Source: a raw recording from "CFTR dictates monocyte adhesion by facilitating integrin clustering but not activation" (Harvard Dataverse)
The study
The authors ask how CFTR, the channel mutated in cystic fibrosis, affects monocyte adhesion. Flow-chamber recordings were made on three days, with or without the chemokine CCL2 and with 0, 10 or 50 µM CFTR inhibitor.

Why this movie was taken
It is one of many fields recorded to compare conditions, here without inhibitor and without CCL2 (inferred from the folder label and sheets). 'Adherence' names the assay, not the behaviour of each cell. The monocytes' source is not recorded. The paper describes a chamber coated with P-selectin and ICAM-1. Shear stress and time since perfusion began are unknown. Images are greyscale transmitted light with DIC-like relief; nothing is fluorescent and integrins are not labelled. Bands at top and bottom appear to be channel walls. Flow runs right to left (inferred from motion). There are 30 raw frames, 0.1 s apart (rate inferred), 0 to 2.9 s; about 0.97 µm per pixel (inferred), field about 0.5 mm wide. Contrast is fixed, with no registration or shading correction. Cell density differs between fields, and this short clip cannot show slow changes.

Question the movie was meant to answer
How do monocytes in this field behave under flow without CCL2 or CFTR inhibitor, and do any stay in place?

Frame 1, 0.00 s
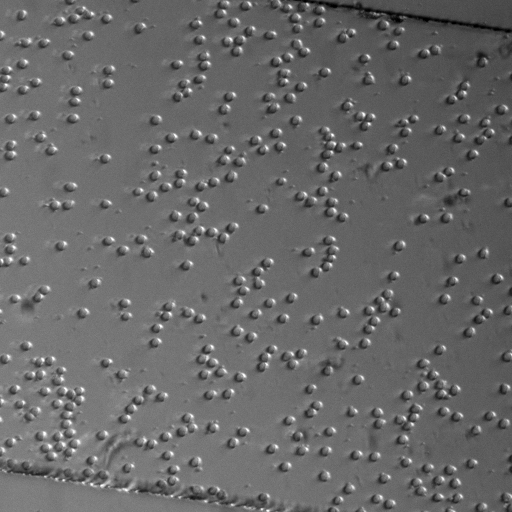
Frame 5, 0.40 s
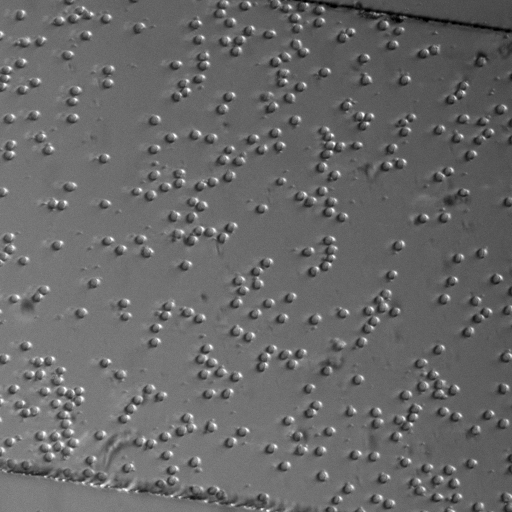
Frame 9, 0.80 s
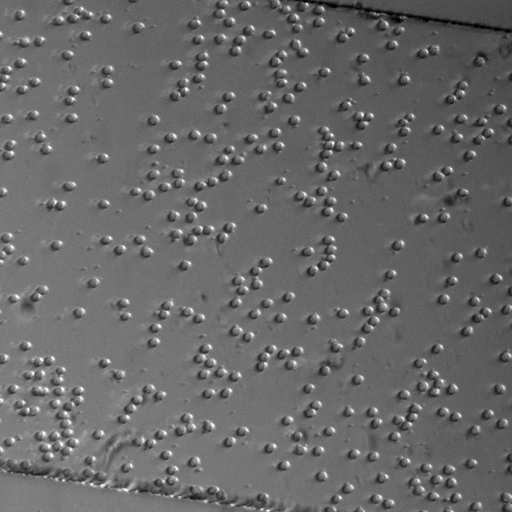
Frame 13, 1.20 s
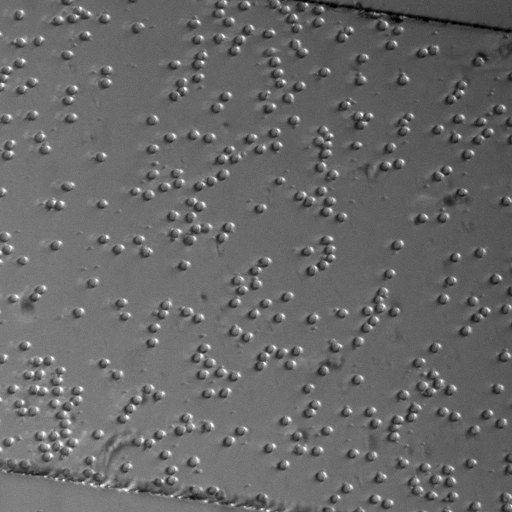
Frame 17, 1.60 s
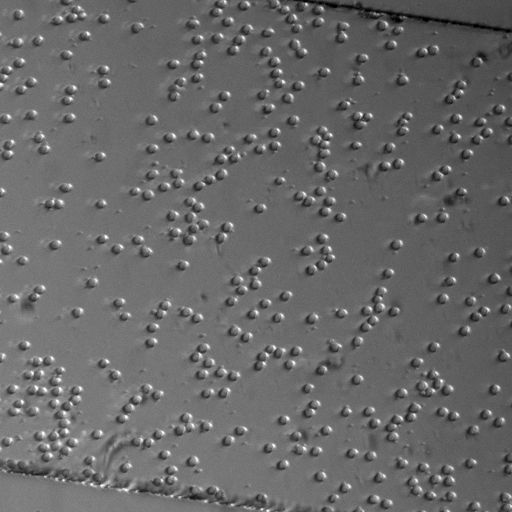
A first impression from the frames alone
Nearly everyone creeps slowly, at similar speed, and it may not be rolling. Seen: most cells creep downstream over 2.9 s; the notes give a median near 6 µm with the middle half at 4-8.5 µm. For a cell about 10 µm wide, 6 µm of pure rolling is roughly a fifth of a turn, so relief features should visibly shift. Rotation has not been demonstrated. Inference: slow rolling on many selectin bonds, sliding, or lengthening membrane tethers could all give this creep. The answer changes what 'rolling' means in the no-CCL2 condition.

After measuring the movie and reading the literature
Slowly creeping monocytes change pattern, consistent with rolling
Without chemokine nearly all tracked monocytes creep a few micrometres in three seconds, and their internal pattern changes in step with distance travelled while most stuck cells keep theirs, which fits ordinary rolling better than rigid sliding, although the angle turned was not measured.

First, what is missing: I could not measure how far each cell turns per micrometre, so the first reader's test, marks turning in proportion to travel, is not met. Attached particles are poor gauges; one bead swung forward 3.6 px while its cell moved about 0.8 px. No tether is resolved and no blocking control exists.

The creep is real. Of 273 cells tracked through the clip, the median went 6.2 um downstream and 1.5% moved less than 1 um. 'Similar speed' is loose: between-cell CV 0.44. Two other no-CCL2 fields match; over 90% of tracked cells in two CCL2 fields stay put.

Rigid sliding predicts that a cell keeps its internal pattern. After registering each cell on its centroid and removing the average relief, 181 of 181 non-touching cells that travelled at least 3 um in the main movie, and 576 of 580 over three no-CCL2 movies, lost more pattern than 95% of 200 arrested cells. Loss follows travel (partial rank correlation -0.53) and not time (0.00). Artificially slid arrested cells keep 0.96-0.97.

Rolling also predicts that pattern spreads along the flow, upper features going forward and lower ones back. It does, beyond a matched non-directional null, in 4 of 4 movies. Synthetic yaw gives no such spread.

Several results go against or limit this. Only 336 of 550 cells are individually positive for the directional spread, which is also smaller than in an idealised roll; an unmatched null gave 0.061, close to the observed values. Of 14 near-stationary no-CCL2 cells, 7 also changed pattern, so part of the change may be wobble or deformation. Field 7 falls from 204 to 158 of 207 with another template. A central-flow test found zero net shift, and a pole comparison was null.

Could processing make this? Registration and template subtraction affect the size of the residual, as field 7 shows, but the same steps leave arrested and synthetic-slid cells near 0.98. Projection mixes upper and lower features, which may explain the zero net shift.

Seen: creep, travel-linked pattern change, along-flow spread. Inferred: rotation. Untested: P-selectin dependence, slip, tethers. The claim covers tracked, non-touching cells moving at least 3 um. The source paper could not be opened. The nearest opened paper, PMC5349612, already shows label-free turning of HL-60 cells on P-selectin; monocytes doing likewise is expected. Ordinary slow rolling is the best account, about 80%.

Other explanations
(1) Rigid sliding or tether-lengthening translation without turning, as main behaviour: about 5%. Against: 576 of 580 versus synthetic slides at 0.96-0.97. For: no calibrated angle.
(2) Rolling with partial slip or tether extension: about 25% that it contributes measurably; overlaps with the main explanation. For: within-cell 0.5 s step CV 0.44; directional excess below the idealised roll. Against: no tether resolved.
(3) Yaw, wobble or shape change coupled to travel: about 15% as main cause. For: the bead on cell 86 swung forward 3.6 px while the cell moved about 0.8 px, at a roughly constant in-plane radius, too fast for a rigidly rolling mark unless loosely attached; 7 of 14 near-stationary cells changed pattern. Against: synthetic yaw has no directional excess; observed excess beats the matched null. Directional deformation was not simulated.
(4) Imaging or analysis artefact as main cause: about 3%. Against: arrested cells keep 0.979, floor texture barely matters. For: residual amplitude depends on the subtracted template (field 7).

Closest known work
Nearest, PMC5349612 (opened passages): label-free rotation tracking of HL-60 cells on P-selectin; cells with traction obey v = r*omega, with cumulative angle linear in displacement. Same: P-selectin surface, unlabelled internal marks, travel-linked turning. Differs: HL-60, dark-field at 25x, true angles; here monocytes, DIC-like relief at about 1 um/px, no angle. Left as new: only that monocytes on P-selectin/ICAM-1 show travel-linked pattern change, which is expected.
PMC4928115 (opened passages): mouse neutrophils rotate on P-selectin at 10 dyn/cm2 while forming 2-30 um tethers; tether breaks cause microjumps. Differs: neutrophils, high shear, side view, membrane dye.
PMC13685610 (opened passages): authors' later-cited framework, selectin rolling then chemokine-induced integrin adhesion; no rotation measurement in the passages read.
PMC8230032 (not opened, abstract only): neutrophil tether mechanics review.

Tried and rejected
Central optical flow: zero net shift, no positive control, not used. Pole comparison: null and DIC-confounded. Arc fit to the bead on cell 86: rms 0.61 px, rate -0.23 rad/px with an offset at its bound, rejected as a gauge. Kymographs of attached particles: mixed, some marks may be floor debris. First floor-texture estimate 7.6 grey levels probably included walls; masked free floor gave 0.8. Unmatched directional confidence intervals were not enough, since a synthetic non-directional replacement gave 0.061; replaced by the matched null. CCL2 fast movers in a check (n=4 per movie) kept higher correlation; with non-touching cells moving >=3 um, 5 of 7 and 7 of 7 change. A check returned nothing; rewritten as a check.

